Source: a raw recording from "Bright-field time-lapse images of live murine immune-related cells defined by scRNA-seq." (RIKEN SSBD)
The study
The depositors filmed single live mouse cells, then isolated each with an automated cell picker and profiled it by single-cell RNA sequencing, which gave its type. One set covers three cell lines (T cell, leukemia, hematopoietic progenitor); the other covers primary blood CD4+ T, CD8+ T and B cells.

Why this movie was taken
It is one of many single-cell recordings linking bright-field appearance over time to a sequencing-based identity. This cell was assigned to the hematopoietic progenitor line; the three lines were apparently imaged as a mixture (inferred from the file name). No treatment, stimulus or control is recorded; medium, temperature and substrate are unknown. Greyscale transmitted light, one focal plane, Nikon Ti2-E, 20x objective; no fluorescent marker, and brightness is optical contrast that depends on focus. 30 frames, 1 min apart, 0 to 29 min. The field is a 32 x 32 µm crop, enlarged 4x to 0.08 µm per pixel, with fixed contrast and no frames dropped or averaged. The crop appears to be re-centred on the cell in each frame (inferred), so travel across the dish cannot be read.

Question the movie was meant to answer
No specific question is recorded for this movie; one can ask whether, and how, the cell's outline, size and internal texture change over 29 min.

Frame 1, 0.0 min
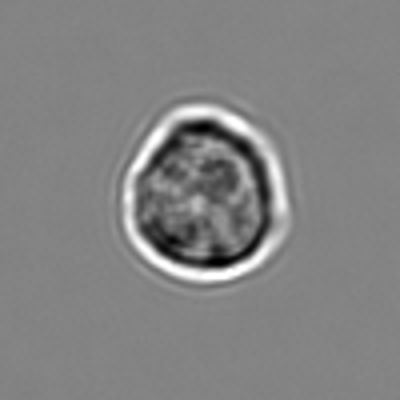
This is a single mouse cell from a hematopoietic progenitor line, a blood-forming cell that normally grows in suspension and divides without spreading on a substrate. In such cells a large nucleus typically fills much of the volume, surrounded by a thin layer of cytoplasm carrying mitochondria and vesicles. Beneath the plasma membrane, an actomyosin cortex under tension pulls the cell toward a sphere. Where the cortex weakens or actin polymerises locally, the membrane can bulge as a bleb or ruffle, so the outline reports on cortical mechanics. With no stimulus recorded, the movie probes spontaneous behaviour over half an hour, in a cell later identified by its RNA.

At the start the cell is compact and apparently intact, about 11–13 µm across, with a continuous, sharply refracting edge and no long protrusion. Its cortex is not uniformly rounded: the cell tapers gently at one end, with flattened flanks, and one side has a small, fainter shoulder that could be a low bleb or ruffle. The mottled interior probably mixes nuclear texture with overlying organelles; without a label, I cannot draw the nuclear boundary or call the darker patches nucleoli. Nothing indicates condensed mitotic chromosomes, a cleavage furrow or apoptotic fragmentation, so interphase is the likeliest state.

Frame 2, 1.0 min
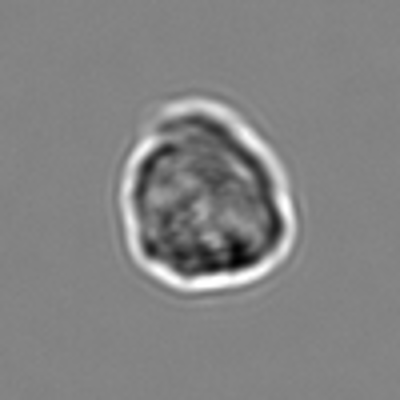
The cell is remodelling its cortex within a minute: the tapered end has pushed out a broad, low cap, and the cell is about 1 µm longer. The cap's smooth, pale contents and the abrupt notch where it meets the neighbouring flank suggest cytoplasm with few organelles behind a locally yielding membrane. This could be a bleb, driven by pressure from cortical contraction elsewhere, or a blunt protrusion pushed by actin polymerisation; one-minute sampling cannot separate them. The faint shoulder on the other flank now has a well-defined edge and a filled interior, so it was probably a real bulge into which cytoplasm has spread.

Dark, granular material now lies mainly at the end opposite the cap, where the outline has become angular. Organelles may have shifted rearward as the cell began to polarise, but rolling or a focus change could also rearrange this texture. Whether the asymmetry persists will show if this is polarity or a passing shape fluctuation.

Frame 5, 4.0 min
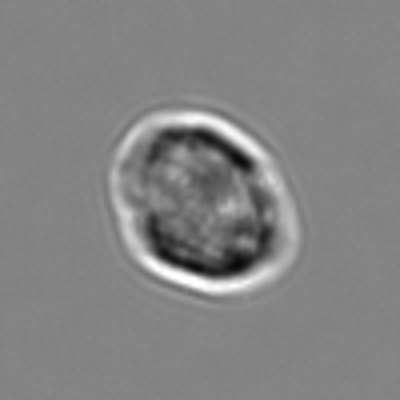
The cell is cycling through short-lived bulges rather than building a lasting front. By 2 min the cap had merged into the outline and its notch was gone, while a small pale bulge appeared on one flank. By 3 min that too had been absorbed, leaving a smooth egg shape. Between 3 and 4 min two broad, pale bulges formed on opposite flanks, widening the cell by nearly 2 µm.

Both look like organelle-poor cytoplasm outside the granular cell body, whose dark margin remains partly visible beneath one bulge and is interrupted at the other. This favours blebbing: the membrane probably lifts off or the cortex yields locally, pressure pushes cytosol out, and a rebuilt actomyosin cortex draws it back. Broad actin-driven ruffles remain possible.

The dark material still lies mostly at the same end, so some internal asymmetry may persist, but the shifting bulge sites weaken the earlier suggestion of front-rear polarity. Rolling could contribute to these apparent shifts.

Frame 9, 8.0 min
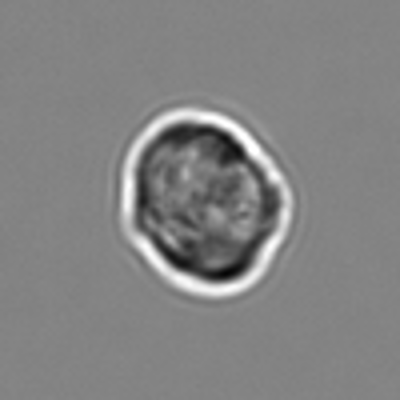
The progenitor keeps deforming and recovering within about a minute, which suggests that its cortex alternates between local yielding and repair. The two flank bulges had largely merged into the outline by 5 min, leaving straight flanks and blunt corners. By 6 min one end formed a broad lobe, set off by a sharp notch on one flank and a shallower dent on the other. This lobe contained granular material, unlike the pale bulges, so local actomyosin contraction may have squeezed the cell body itself. It was gone by 7 min, which argues against a cleavage furrow.

At 8 min a small bulge sits on one flank with the cell-body margin visible beneath it, again consistent with a bleb. The cell is about 1.5 µm narrower than at 4 min, probably because the paired bulges retracted rather than because it lost volume. Dark material now borders both ends, so the earlier suggestion of a persistent internal asymmetry no longer holds well; much of that darkness may be edge refraction.

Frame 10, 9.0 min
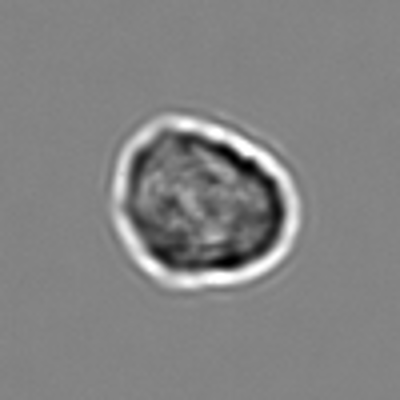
The progenitor has redistributed its contents rather than changing size: it is about 1 µm shorter along its former long axis and about 1 µm wider across it, so its projected area stays roughly constant. The flank bulge is no longer distinct. That side is now a broad, rounded end, with granular material close to a continuous edge and no inner cell-body margin. The cell body may therefore have flowed into the bulge as a new cortex formed beneath its membrane, rather than the bleb simply being pulled back; re-centring prevents me from telling which edge moved.

Elsewhere, the cell has straight flanks meeting at blunt corners, and a small kink lies beside the new broad end. Uneven actomyosin tension could flatten these stretches and push cytoplasm toward the wider side. The internal texture has also rearranged, so rolling remains a plausible contributor. One frame of widening is not evidence of stable polarity.

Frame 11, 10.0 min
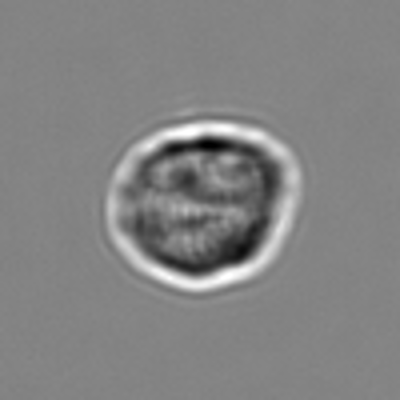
The progenitor has mainly turned in the plane of view, by about 45° within a minute, carrying its shape with it. The broad end, the blunt corner and the flat flank of 9 min reappear together at new positions, and the internal texture has shifted by about the same angle, so most of the outline change needs no new contraction or bulging. A weakly attached cell in suspension could be turned by flow, or by its own shape changes. A shift of the broad end around the field is therefore not evidence that the cell has changed its polarity.

Some real remodelling remains: the kinks along the flank beside the former corner have smoothed, as expected if local actomyosin tension eased, and the pointed corner is blunter. Overall size is little changed.

One end has a softer edge with grey material inside it, which could be a low bulge of organelle-poor cytoplasm. The edge opposite is also soft and the interior is streaked along the same line, so sideways smear of the image is at least as likely.

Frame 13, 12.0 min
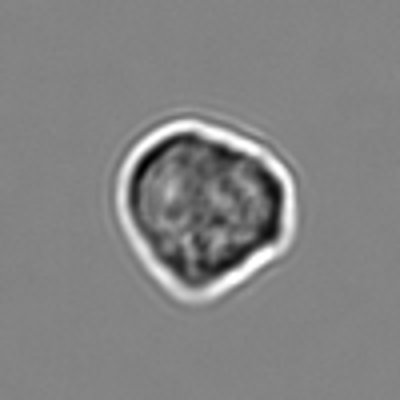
The progenitor again forms and loses a small bulge, then settles into a more angular shape. At 11 min a pale, faint-edged bulge sits at one corner, outside the dark margin of the cell body and bounded by dents, as expected of a bleb. By 12 min only a blunt corner with a slight lip remains, next to a straight flank leading to a newly tapered end. Cortex reassembly probably drew the bulge in, while uneven actomyosin tension flattened the flank and pushed cytoplasm toward the taper. The cell is about 1 µm narrower one way and 1 µm longer the other, so the contents are redistributed without clear volume loss.

The soft-edged side suspected of bulging at 10 min is now smoothly curved with a continuous dark margin; a low bulge may have resolved, or focus changed. Two dark spots in a paler interior region at 11 min could be nucleoli, but they cannot be followed to 12 min, so rolling or refocusing remains possible.

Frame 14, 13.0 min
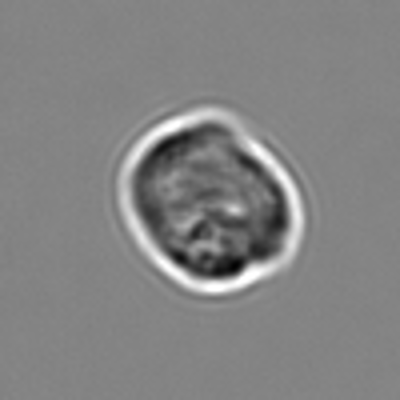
The progenitor has relaxed the taper it formed at 12 min and is yielding at two other places along its cortex. The tapered end is now broadly rounded, so cytoplasm probably flowed back as local tension eased, and the overall size is little changed. At the opposite end, a low cap has risen beside a new dent. Its contents are smooth and grey, the dark margin is interrupted beneath it and its edge is fainter, as expected of an early bleb filling with organelle-poor cytosol.

The blunt, lipped corner has become a rounded shoulder, set off by a notch from the former taper. Its contents are darker than the cap's, so it may be cell body squeezed outward by local contraction rather than a fresh bleb.

Coarse, high-contrast structures now lie mainly toward the former taper, with smoother texture opposite. Organelles could be clustering beside a large nucleus, but rolling or refocusing could produce the same change.

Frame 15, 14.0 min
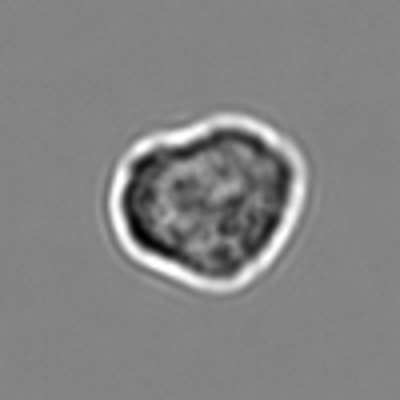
The progenitor has turned in the plane of view by about 50°, while its cortex reshapes on the way. The dent that stood beside the pale cap has been carried round with the cell and probably is the shallow concavity now seen, rather than a new indentation. The coarse granules have moved by about the same angle, so the organelle group near the former taper has probably persisted, though it looks looser.

Other changes are not explained by turning. The cap's site now has a continuous dark margin with granular material close behind it, which fits a bleb whose cortex has re-formed with cell body flowing in. The notch beside the shoulder has filled out. The side next to the granules, rounded a minute ago, now runs through a nearly straight flank into a blunt corner, so actomyosin tension has probably flattened that stretch and pushed cytoplasm toward the corner.

The projected area is about 5% larger, so nothing suggests volume loss. The indentation is one-sided, unlike a cleavage furrow.

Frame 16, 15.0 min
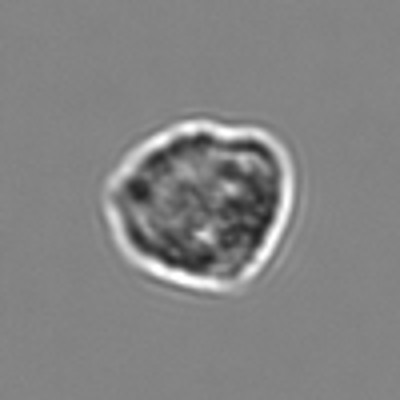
The progenitor has pulled out a new small point at the end beside the former concavity, while the concavity itself has filled into a nearly straight flank. The point has a faint, thin edge and an interrupted dark margin, as expected of a low bleb or a small actin-driven protrusion starting there. A shallow dent now lies farther along the same side, and the blunt corner opposite has sharpened. The texture and the overall outline keep their orientation over this minute, so in-plane turning does not explain these changes; uneven cortical contraction is more likely, perhaps with some out-of-plane rolling. The projected outline is about 5% smaller, which could reflect rounding in depth rather than volume loss.

Coarse dark granules still lie mainly on the side away from the point, near the blunt corner where they were at 14 min, with finer texture elsewhere, so this organelle group may be lasting for minutes. A compact dark body just behind the point, about 1.5 µm across, could be a vesicle or granule; a fainter patch lay nearby at 14 min, so refocusing may simply have sharpened it.

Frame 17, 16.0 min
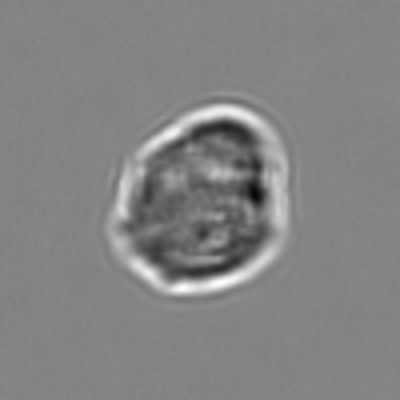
The progenitor has probably turned in the plane of view by about 30°, and its cortex yields at one side as it does so. The broad dome now at one end lies where that turn would carry the blunt shoulder next to the 15 min dent, and the small faint-edged bulge lies where it would carry the point, so neither need be new. The texture is too smeared at this moment to confirm the turn independently.

The dent beside the dome has partly filled and the cell is about 0.6 µm longer in its longest dimension, with a projected area about 5% larger. Local actomyosin tension may have eased there and let cytoplasm flow toward the dome. A low, pale strip beside the faint bulge lies outside the dark cell-body margin and ends at a sharp step; it could be a bleb filling with organelle-poor cytosol.

The opposite flank also has a broad, dim edge, but the interior is streaked along the line joining these two soft sides, so sideways smear probably exaggerates both. The same smear could hide the coarse granules and the compact dark body, so their loss from view does not show that the organelles dispersed.

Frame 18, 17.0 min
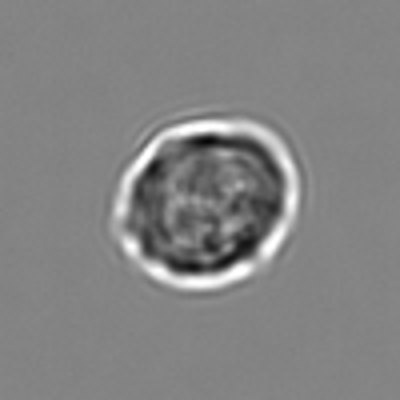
The progenitor has pulled in most of its bulges and rounded up, as expected when a rebuilt actomyosin cortex carries tension more evenly. The dome seen at 16 min has flattened into a broad curve, shortening the cell by about 1.5 µm with little change across. Its smaller projected area could reflect thickening in depth as it rounds, so volume loss is not required.

The pale strip has lost its sharp step, and granular material now reaches close to the edge there, consistent with bleb resolution. The small faint-edged bulge beside it persists as a reduced, soft corner, so recovery is incomplete. The dim flank opposite now has a crisp edge and dark inner margin: a shallow bulge may have retracted, but the streaking of the previous minute has also gone, so a sharper image may account for it.

A mottled, roughly round central region within a darker rim could be the nucleus surrounded by cytoplasm, but the curved bands there may be diffraction, so I would not draw a nuclear boundary.

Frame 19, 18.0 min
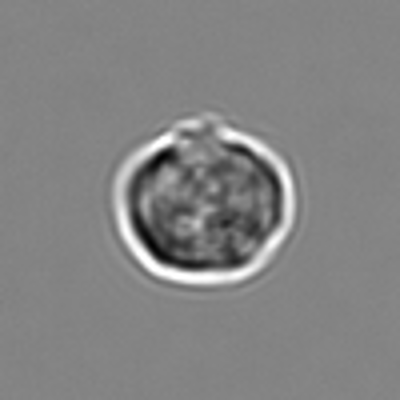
The progenitor has concentrated its yielding at one small stretch of cortex while the rest rounds up and smooths. A new bulge, roughly 4 µm wide and 1 µm high, stands where a continuous dark margin lay a minute ago. Grey, smooth material now fills a gap in that margin and runs out to a thin, uneven edge, as expected of a bleb: more uniform actomyosin tension probably raised internal pressure, and cytosol escaped where the cortex or its membrane attachment was weakest. The bulge's broken, double-peaked edge would also fit a small actin-driven ruffle.

The soft corner left at 17 min has become a smooth curve, so that bleb probably finished retracting. Neither the outline nor the texture can be matched across this minute, so the cell may have turned; the soft corner could even have been carried to the new site, but the sharply notched bulge now there is much more distinct than that corner was.

The curved internal bands have given way to irregular mottling, which supports not having drawn a nuclear boundary from them.

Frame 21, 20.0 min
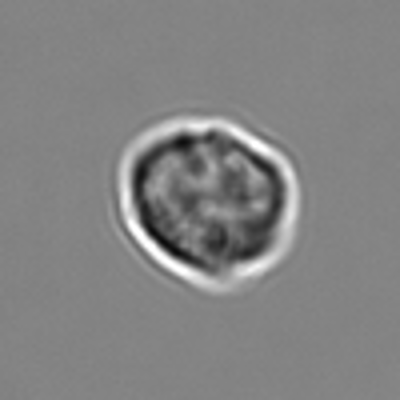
The progenitor has completed another cycle of bulging and recovery, then redirected its cortical tension. By 19 min the 18 min bulge was gone, a continuous dark margin lay beneath its site and the cell was nearly round, so cortex had probably re-formed there and drawn the cytosol back. A ruffle folding in would look similar.

By 20 min the cell has turned by roughly 25° in the plane of view, but turning a nearly round cell cannot create its new shape. Two roughly parallel flanks have straightened on opposite sides, and a blunt point has formed almost opposite the old bulge, where the margin was intact a minute earlier. Its faint edge and interrupted margin suggest an early low bleb, with actomyosin contraction along the flanks perhaps pushing cytoplasm into it. A small dent near the old bulge site may mark locally strong contraction. The two indented regions do not form a paired furrow, so division is not indicated.

The broad mottling inside has turned with the cell, so part of the internal rearrangement is simple turning. A dark patch about 2 µm wide behind the point could be an organelle or nucleolus, but refocusing or rolling is as likely.

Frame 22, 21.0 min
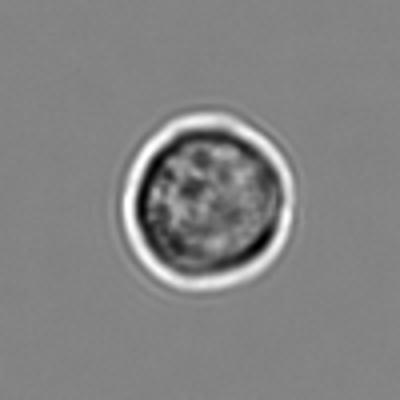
The progenitor has rounded up again, as expected if its actomyosin cortex now carries tension more evenly. The blunt point is gone and a continuous dark margin underlies its site, consistent with a low bleb drawn in as cortex re-formed. The long flank beside it has changed from straight to curved. The cell is about 1.5 µm shorter along its former long axis and about 1.4 µm wider across it, with no change in projected area, so its contents have been redistributed within the plane and neither thickening nor volume loss is required.

The dent has filled into a low dome with slightly concave shoulders, suggesting that contraction there relaxed and cell body moved outward, although the cell may also have turned. On one side the dark margin has faded beside a small kink, with a fine curved line just inside. This could be a shallow new bleb over the cell-body margin, or diffraction.

Several dark spots, about 1–1.5 µm across, now lie mostly in one half, with finer texture opposite. They could be organelles or nucleoli, but the sharper detail suggests refocusing or rolling.

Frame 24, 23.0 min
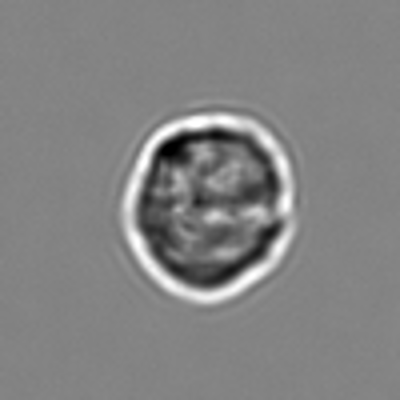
The progenitor goes through another round of local yielding and turns in the plane of view as it recovers. By 22 min a broad, uneven-edged bulge stands outside the dark cell-body margin, where that margin was thick and continuous a minute before. A smaller, faint-edged one sits across the same end, and the low dome opposite has merged into the curve.

By 23 min the cell has turned by about 30°, which brings the broad bulge's site to the place where a small lip now breaks the outline and the dark margin is interrupted. The lip is therefore probably what remains of that bulge, and its neighbour has gone. The rest of the margin is firm, so cortex has probably re-formed over most of the weak stretch. A straight flank runs into a blunt taper; the cell is about 1 µm longer with little change in width, and its projected area is about 8% larger, perhaps because it has flattened slightly.

From the lip a dark-and-pale band crosses much of the cell. This could be a surface crease from local contraction, or displaced organelles or nuclear folds. Without a matching indentation opposite, it is not convincing cytokinesis.

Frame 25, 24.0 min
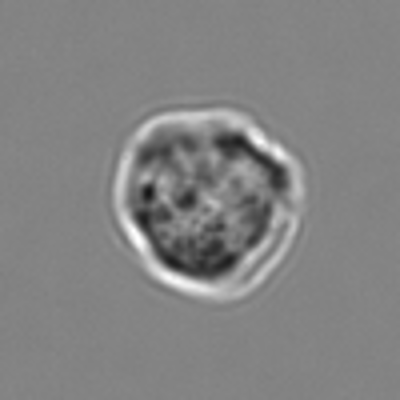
The progenitor has detached membrane along a long stretch of flank, giving one of the clearest bleb-like shapes so far. Where the edge beside the lip was single and backed by a thick dark margin at 23 min, a smooth crescent roughly 1–1.5 µm deep now separates the outer edge from a second, inner boundary around the granular cell body. The inner line may be the old actomyosin cortex left behind while cytosol fills the space, although a thin, folded-back ruffle could look similar. The crescent ends near where the lip stood, so the lip may have marked the edge of this weak stretch, but only if the cell did not turn, which cannot be checked here.

The cell is about 1.5 µm wider with little change in length, and its projected area is the largest so far, about 9% above the previous minute. Part of that is the crescent. Elsewhere the edge is dimmer and smooth grey material lies outside the granules, perhaps a shallower bulge, but edge contrast has fallen all round, so a focus change probably contributes. A notch nearby, backed by a strong dark margin, suggests local contraction.

The band across the cell has gone, further weakening the cytokinesis reading. Compact dark spots have replaced it, possibly vesicles or nucleoli brought into focus or view.

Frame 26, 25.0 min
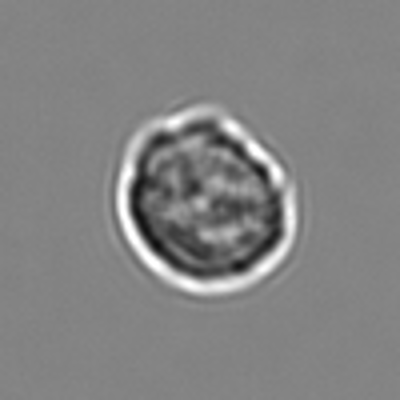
The progenitor has resolved the long flank bleb within a minute and regained a nearly continuous cortex. The crescent's two boundaries are now one strong edge backed by a dark margin. That margin lies about where the pale gap and inner boundary were, and the outer edge has come in only slightly, so cell body probably flowed into the bleb as actomyosin re-formed under its membrane, with modest retraction. A ruffle folding back remains possible, and re-centring limits this comparison.

On the formerly dim side, the smooth grey zone has given way to a darker margin, a new dent and a blunt point. Local contraction probably indented this stretch, while the notch beside it has partly straightened. The cell is about 1 µm narrower and little changed in length, so volume loss is not required.

The compact dark spots have become softer, broader patches while the margin has darkened almost all round; this suggests a focus shift, which could exaggerate the apparent cortical recovery.

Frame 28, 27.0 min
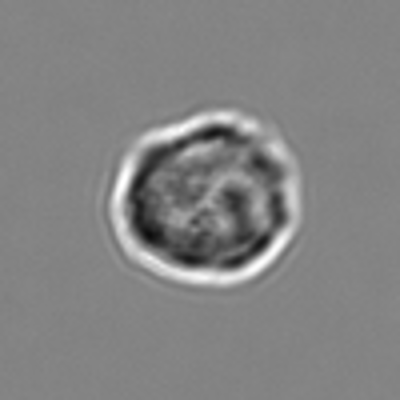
The progenitor has moved its weak cortex to new sites while redistributing its contents. By 26 min the dent and blunt point had smoothed into a curve. At the opposite end, a low, faint-edged bulge about 3–4 µm wide broke a margin that had been continuous at 25 min. By 27 min that bulge is gone and a dark margin underlies the site, so actomyosin probably re-formed there and retained or drew in the cytosol, as in a bleb cycle.

The straight flank beside the former point behaves differently. It has bowed outward by 26 min and stays soft-edged at 27 min, when a gap in its margin holds smooth grey material. Either this stretch is slower to repair or a second bleb has followed the first. The neighbouring flank has meanwhile become slightly concave, probably from local contraction. The cell is about 1 µm shorter one way and 1 µm wider the other, without clear volume loss.

A pale curved line now borders a dark patch inside. It could be a nuclear fold, but a surface crease, rolling or refocusing could also produce it.

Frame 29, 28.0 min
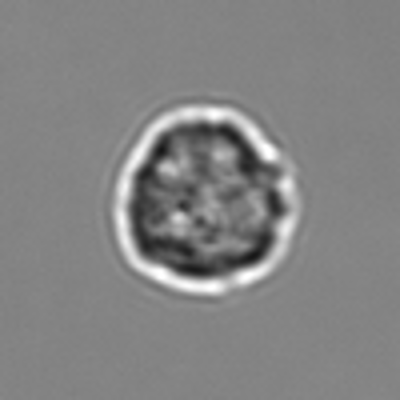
The progenitor has repaired most of its slow, soft-edged flank, leaving the weak point confined to a short stretch beside it. Where the margin was open at 27 min, a straight, crisp edge now has thick dark material behind it, so actomyosin has probably re-formed and flattened this stretch. That fits delayed repair, although a second short-lived bleb is not excluded. The edge ends abruptly in a lip, beyond which grey material reaches a faint, notched outline. This could be a small new bleb, the remnant of the old one, or a ruffle.

The concave flank across the cell from it has filled out as contraction there presumably eased. The cell is about 1 µm longer in one direction and almost unchanged in the other, so its projected area is about 8% larger. Redistribution within the plane does not account for this; the cell may have flattened, shown a different profile or come to a different focus, and its volume cannot be read.

The pale curved line and dark patch have gone, weakening the nuclear-fold reading. Several bright and dark spots, about 1–2 µm across, replace them; they may be vesicles or other organelles, but refocusing or rolling could have revealed them.

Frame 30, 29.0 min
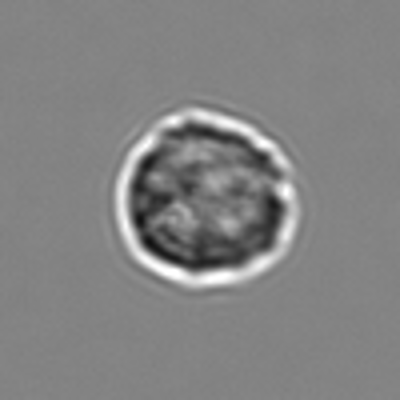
The progenitor ends the recording still repairing its cortex, with the last weak stretch narrowed but not closed. The flank beside the 28 min lip has changed from straight to gently convex. Its dark margin now runs farther toward the lip, and the faint, notched outline beyond has shrunk to a small step, as expected if actomyosin is re-forming beneath a resolving bleb. A ruffle folding in would look similar. On the other side of the cell, a blunt corner has appeared next to a short gap in the margin, possibly a new weak site.

The cell is about 0.6 µm shorter in one direction and little changed across, so it may have thickened in depth. The bright and dark spots have blurred into softer patches, suggesting refocusing or rolling.

Across 29 min, the cell remodelled its cortex repeatedly within minutes and turned several times, but showed no lasting front, division or fragmentation. Its projected area went up and down without a steady trend: it was smallest during the rounder phase from about 17 to 22 min and roughly 10% larger afterwards, which could reflect flattening or focus as well as size. This spontaneous, bleb-like activity fits a living cell, though its molecular cause remains untested.

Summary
This blood-forming progenitor, filmed without a recorded stimulus, behaved as a pressurised body enclosed by a contractile cortex that yielded and recovered, in a cell that also turned. In other cells, actomyosin tension pressurises the cytoplasm, membrane bulges where the cortex weakens or detaches, and new cortex then stabilises or retracts the bleb; a bleb expands in about 10–30 s and retracts over 1–2 min [PMC4632591]. The shapes here fit that cycle, although no protein was labelled and actin-driven ruffles remain possible.

A cap formed at 1 min and was absorbed by 2 min. Paired flank bulges appeared at 4 min and largely merged by 5 min, and a granular lobe came and went between 5 and 7 min. The cell turned in the plane by about 45° between 9 and 10 min, 50° between 13 and 14 min, 25° between 19 and 20 min and 30° between 22 and 23 min, and probably by 30° between 15 and 16 min, carrying corners, dents and points with it. A distinct notched bulge stood out at 18 min, between rounder phases at 17, 19 and 21 min. The clearest bleb-like crescent appeared at 24 min and was gone by 25 min. A softer flank took from 26 to 28 min to firm, and a small notch remained at 29 min. The cell showed no lasting front, division or fragmentation.

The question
The movie answers this partly. The outline clearly changes: it is tapered at 0 min, lobed at 6 min, pointed at 12 min, nearly round at 19 min and edged by a crescent at 24 min. Most deformations resolve within one or two frames, but part of the minute-by-minute change is a fixed shape turning, especially at 10, 14 and 16 min.

Dimensions vary by about 1–2 µm. Some changes are balanced, as at 21 min, when the cell rounded with no change in projected area; others are not, with the area about 9% larger at 24 min and 8% larger at 28 min. There is no steady trend, but the outline is smallest at 17–22 min and about 10% larger at 23–29 min. Another progenitor filmed the same way kept its projected area within about 3%. A single plane cannot separate volume from flattening or focus.

Internal texture changes throughout, from mottled to banded to softly patchy. In several intervals its broad pattern survives: it turns with the cell at 10, 14 and 20 min and holds its place at 15 and 26 min. At other times it cannot be matched, and whether organelles moved within the cell is unresolved, because rolling and refocusing could do the same.

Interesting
1. The cell turns as well as deforms. Outline and texture rotate together by 25–50° within single minutes, and in another progenitor of the dataset a dark vacuole-like body swings round the cell in the same way. Flow, stage motion or the cell's own shape changes could drive it. Confidence is moderate to high for the turning and low for its cause. Filming every few seconds with beads on the membrane and in the medium would separate these.

2. Weak sites cannot be shown to recur. The faint shoulder at 0 min, the lip at 23 min and the notch at 29 min lie on the same side of the field, but the cell turned between them, and edges facing that side are also fainter in two other progenitor movies, so part of the softness is probably optical. Over single minutes a site can persist: the 22 min bulge and the 23 min lip coincide once the turn is allowed for, and the soft flank of 26 min is still open at 27 min. Such persistence is within the usual time of bleb retraction. Confidence is low to moderate. Membrane and F-actin reporters imaged every 1–2 s in 3D would test it.

3. Two kinds of deformation may coexist. Pale bulges (4 and 24 min) suggest cytosol-filled blebs, whereas the granular lobe at 6 min suggests contraction squeezing the cell body. Confidence is moderate for the difference in contents and low for the mechanism. Myosin II inhibition with organelle labels would test the role of contraction; Arp2/3 inhibition would be harder to read, because partial loss of Arp2/3 activity itself triggers blebbing in primary T cells [PMC7028084].

